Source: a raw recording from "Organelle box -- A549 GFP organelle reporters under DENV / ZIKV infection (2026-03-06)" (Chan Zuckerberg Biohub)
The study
Live A549 human lung adenocarcinoma cells, each well carrying one GFP-tagged organelle marker, were imaged in 3D every 6 h on a spinning-disk confocal in two uninfected wells, a Dengue-virus well and a Zika-virus well. The collection allows organelle reporters and label-free phase to be compared across these conditions.

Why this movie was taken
It is one of several fields from the Zika well D5 with the plasma-membrane marker ATP1B3; nobody chose it for what it shows, and it may be uneventful. Left panel: GFP-ATP1B3, a maximum projection that may not span the cells' whole depth, shown reduced in size with gamma 0.7 and fixed contrast; the brightest parts can saturate. Right panel: label-free phase of the same field, one plane, reconstructed from brightfield. 0.353 µm per pixel. Only 4 frames, at 0, 6, 12 and 18 h after the first; filming began a few hours after virus was added, and the exact delay and dose are not given. No channel reports which cells are infected. Cells can move, divide or detach unseen between frames. Bleaching, drift and focus are uncorrected. Fields of one well may overlap and are not independent replicates.

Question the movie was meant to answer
Do the distribution or brightness of ATP1B3-GFP, and the shape, number or arrangement of the cells, change over 18 h in a Zika-exposed well, and if so how?

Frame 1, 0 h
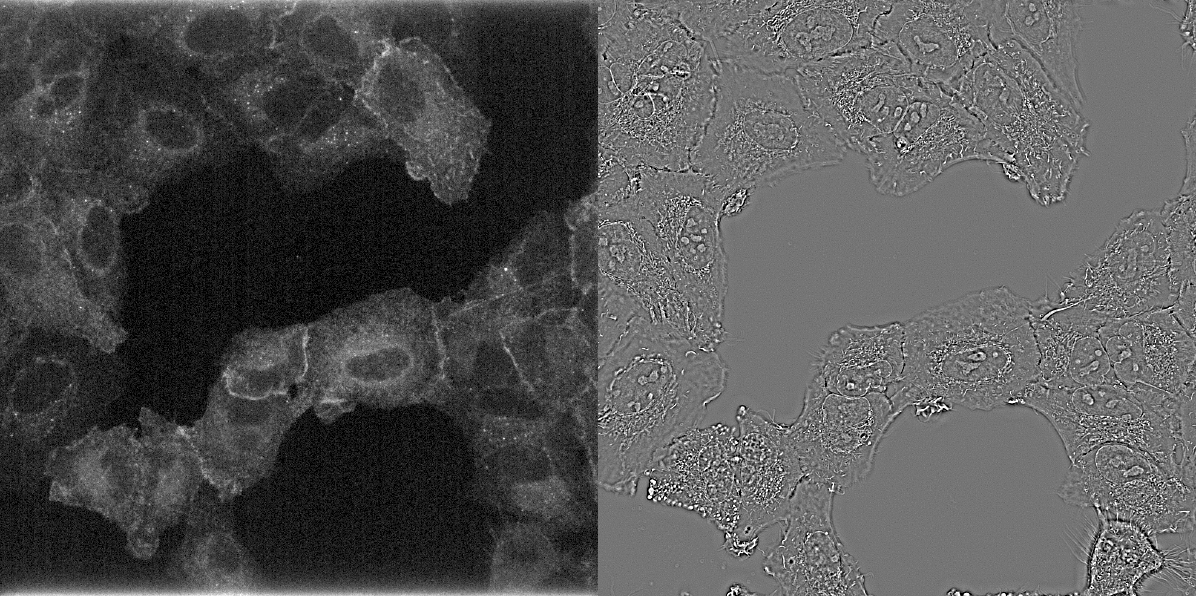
A549 cells are lung epithelial-type cells that spread as flat sheets and pump Na⁺ out and K⁺ in through the Na,K-ATPase. ATP1B3 is a β subunit of that pump. From other work, β subunits assemble with the catalytic α subunit in the ER, help it leave for the Golgi and surface, and are later recycled or degraded through endosomes. The marker therefore reports the secretory route as well as the plasma membrane. Zika virus remodels ER membranes around the nucleus to replicate and exits by the same route, so infection could disturb the pump's delivery, the cell's shape or its survival.

The cells now form an incomplete, well-spread layer around open, cell-free areas, with a narrow bridge of cells between two of them. ATP1B3-GFP lines some cell–cell contacts, where two membranes seen edge-on add up, and spreads hazily over cell bodies. It also surrounds dark nuclei, probably in ER and nuclear envelope, and marks puncta that may be Golgi or endosomes. Expression differs between cells. Phase shows intact nuclei with nucleoli in most cells, but two neighbours at the lower bridge end are densely granular, and one cell near the field's edge is contracted with retraction fibres. Neither state identifies infection, and this early frame is no uninfected baseline.

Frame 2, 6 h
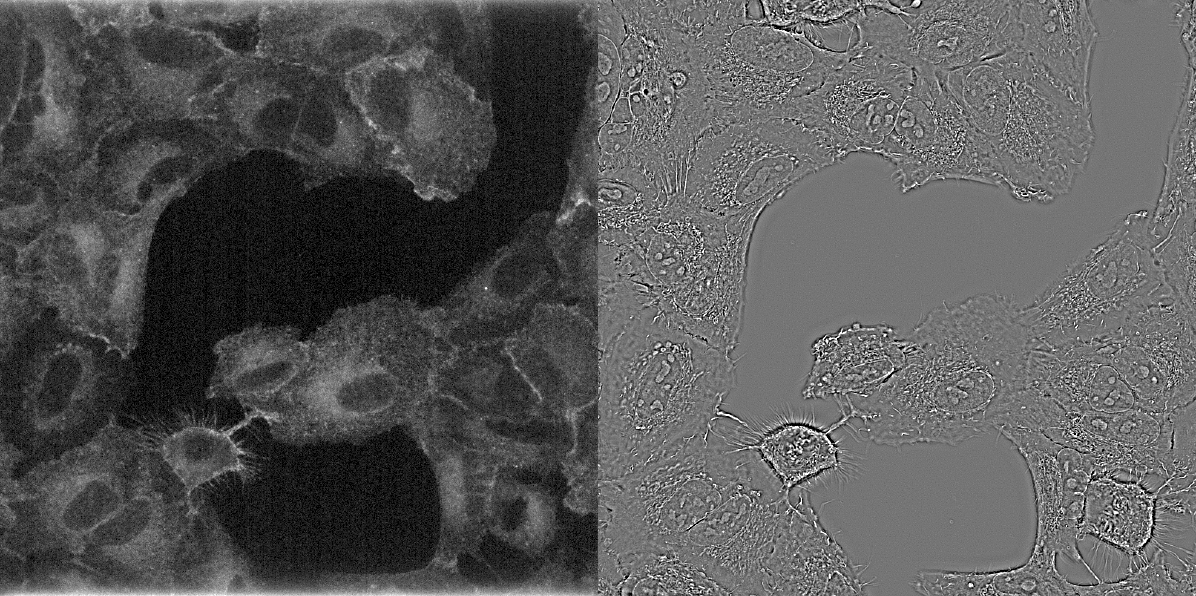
The cells have rearranged the bridge: where a flat cell joined it to the granular pair, a compact cell now hangs by thin tethers between its neighbours. This is probably one of those cells, retracted by actomyosin contraction, although 6 h is too long to trace it. ATP1B3-GFP outlines its edge and radiating fibres, so these carry plasma membrane and probably mark its former footprint. The bright rim may simply be membrane seen edge-on, not extra pump. A dark nucleus-like region argues against a late mitotic stage, but early mitotic rounding, migration or injury remain possible. Contraction is not confined to the bridge: another contracted cell lies at the top edge, and one at the lower right sits about 16 µm from the cell contracted at 0 h. If that is the same cell, its state outlasts ordinary mitotic rounding.

Two well-spread cells occupy the granular pair's area, and the corner opening beside them is gone. If they are the same pair, the granular state was reversible. The opening below the bridge has also shrunk, from about 4,100 to 2,500 µm² in view. The bright junction beside the small bridge cell has faded as the contact reorganised. Mean cell-area GFP is up by roughly a tenth, perhaps from synthesis, retention or focus. Most cells remain spread, and nothing here is specific to Zika.

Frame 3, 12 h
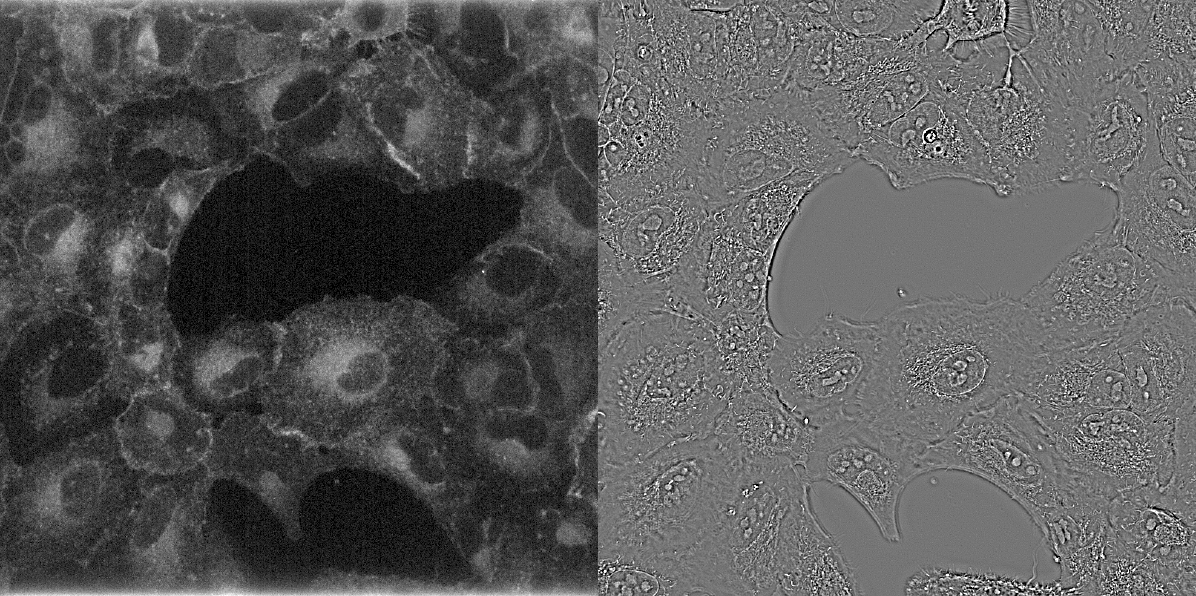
The cells are closing the gaps. They have filled the channel at the upper right, sealing the larger opening into an enclosed hole of about 3,700 µm², and spread across the bridge, probably by lamellipodial crawling, with division possible. Two spread cells now lie where the tethered cell hung, one pushing a narrow protrusion down that splits the lower opening into two lobes. The tethered cell may have respread or divided, since 6 h hides the route. The lower-right contracted cell is gone too, but one at the top edge now has ATP1B3-lined retraction fibres and a thick, spiny cell lies at the bottom edge, so contraction continues elsewhere. The two bridge cells have regained an ATP1B3-lined contact with each other and gained one below.

ATP1B3-GFP has also drawn into tighter pools beside the nucleus in many cells, and some nuclei are indented by them. In the protruding cell the nucleus curves round a round granular body about 10 µm across that coincides with such a pool. This suggests pump subunit gathered in ER or Golgi. In other work, Zika concentrates ER into perinuclear compartments of 50–300 µm² from about 16 h after infection (PMC10754076), so size and timing could fit. Uninfected fields of this experiment also have juxtanuclear pools, mostly broader crescents, so the pools alone do not identify infected cells.

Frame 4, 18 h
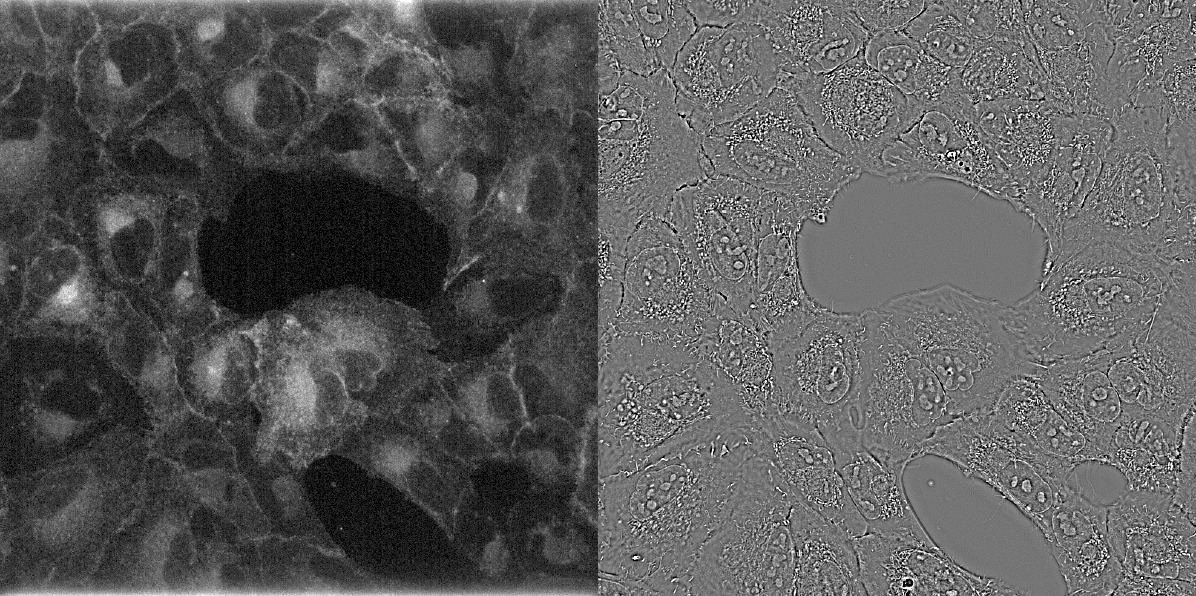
The layer keeps closing its openings, so many cells can still crawl, hold contacts and keep their shape. Cells have filled the narrow right end of the upper hole, now about 2,500 µm², and the left lobe of the lower one, about 900 µm² in view. Both have mostly smooth borders, which fits crawling combined with edge tension, though actin is unlabelled; the bridge cell still bulges into the upper one. At the lower right a gap about 20 µm across has opened where cells covered the ground at 12 h. Thin fibres cross it, so neighbours probably pulled back there. The contracted cells at the top and bottom edges are no longer seen.

On the bridge, the large bright cell's territory now holds two adjacent nuclei, each with its own ATP1B3 pool. A thin ATP1B3 line and a dark phase line run between them, which favours two cells, by division or a neighbour moving in, over one binucleate cell. ATP1B3 is stronger there, but overlapping cells would add signal.

ATP1B3 traces thin contacts above and left of the hole, so the surface still carries pump subunit. Compact pools beside indented nuclei persist, perhaps Golgi or gathered ER. Widespread rounding or loss is absent. In A549 cells given Zika at one infectious unit per cell, rounding began only about 24 h after infection (PMC9431523), so infection with little visible damage remains possible but unproven.

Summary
A549 cells carry the Na,K-ATPase β3 subunit, ATP1B3, through the ER and Golgi to the surface, so the marker reports both the secretory route and the membrane. At 0 h they formed an incomplete layer, with ATP1B3 on some contacts, around nuclei and in puncta. By 6 h the narrow bridge had been rearranged: a contracted cell hung there by ATP1B3-lined tethers, two others were contracted elsewhere, and two well-spread cells occupied the granular pair's area. By 12 h cells had closed the upper-right channel, enclosing the larger opening, and spread cells occupied the contracted cell's site. Tighter ATP1B3 pools now lay beside many nuclei, some of them indented. By 18 h cells had narrowed both openings and sat closer together, although one small gap had opened, while ATP1B3 traced many thin contacts. Open ground fell from about 30% of the field to 22, 12 and 8%. Crawling, division and edge tension probably worked together to close the layer. If Zika was replicating, it had not stopped most cells from spreading and keeping contacts.

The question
The movie answers partly. Between 0 and 18 h ATP1B3-GFP shifted from a mostly diffuse and perinuclear pattern toward compact juxtanuclear pools, clearest at 12 and 18 h, while surface contacts remained. Mean cell-area signal rose by roughly a tenth by 6 h and then stayed level, but uncorrected focus, bleaching and cell overlap prevent firm measurement. The cells filled open ground, and the visible nuclei rose from very roughly 25 to 45 by eye, although immigration and division cannot be separated. Contracted cells appeared at 0 h (one), 6 h (three) and 12 h (top and bottom edges); none is obvious at 18 h, and there was no widespread loss. Three uninfected fields of the same experiment also filled open ground, brightened slightly by 6 h and held contracted cells with retraction fibres, so none of these points to Zika. Juxtanuclear pools occur there too; small round ones looked commoner in this and another Zika field from 12 h, but the difference depends on how pools are defined, and the two fields share one well. Whether Zika caused any change is therefore not answered, since nothing marks infected cells.

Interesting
1. Many nuclei are indented against a juxtanuclear ATP1B3 pool (12 and 18 h), and one curves round a granular body about 10 µm across at 12 h. The association is clear; its cause is not. Zika-gathered ER would fit in size and timing (PMC10754076), but so would an enlarged Golgi, reporter build-up or crowding, and uninfected cells also have pools. Staining for viral NS3 or dsRNA with ER and Golgi markers, in density-matched Zika and uninfected wells, would separate these.

2. Contracted cells, some with ATP1B3-lined fibres, disappear without obvious debris, and spread cells occupy the bridge site by 12 h. Reversible retraction or mitotic rounding is plausible, death less so, though detachment could be missed; confidence is moderate to low. Imaging every 5–10 min with DNA and death dyes would tell.

3. The bright bridge cell's territory contains one visible nucleus at 12 h and two adjacent nuclei at 18 h, each with its own ATP1B3 pool and with a thin ATP1B3 line between them. A recent division or a neighbour moving in fits best; failed cytokinesis or fusion is less likely, although the line could partly be nuclear envelope. Tracking nuclei and membrane in 3D at short intervals, with a junction stain, would decide.

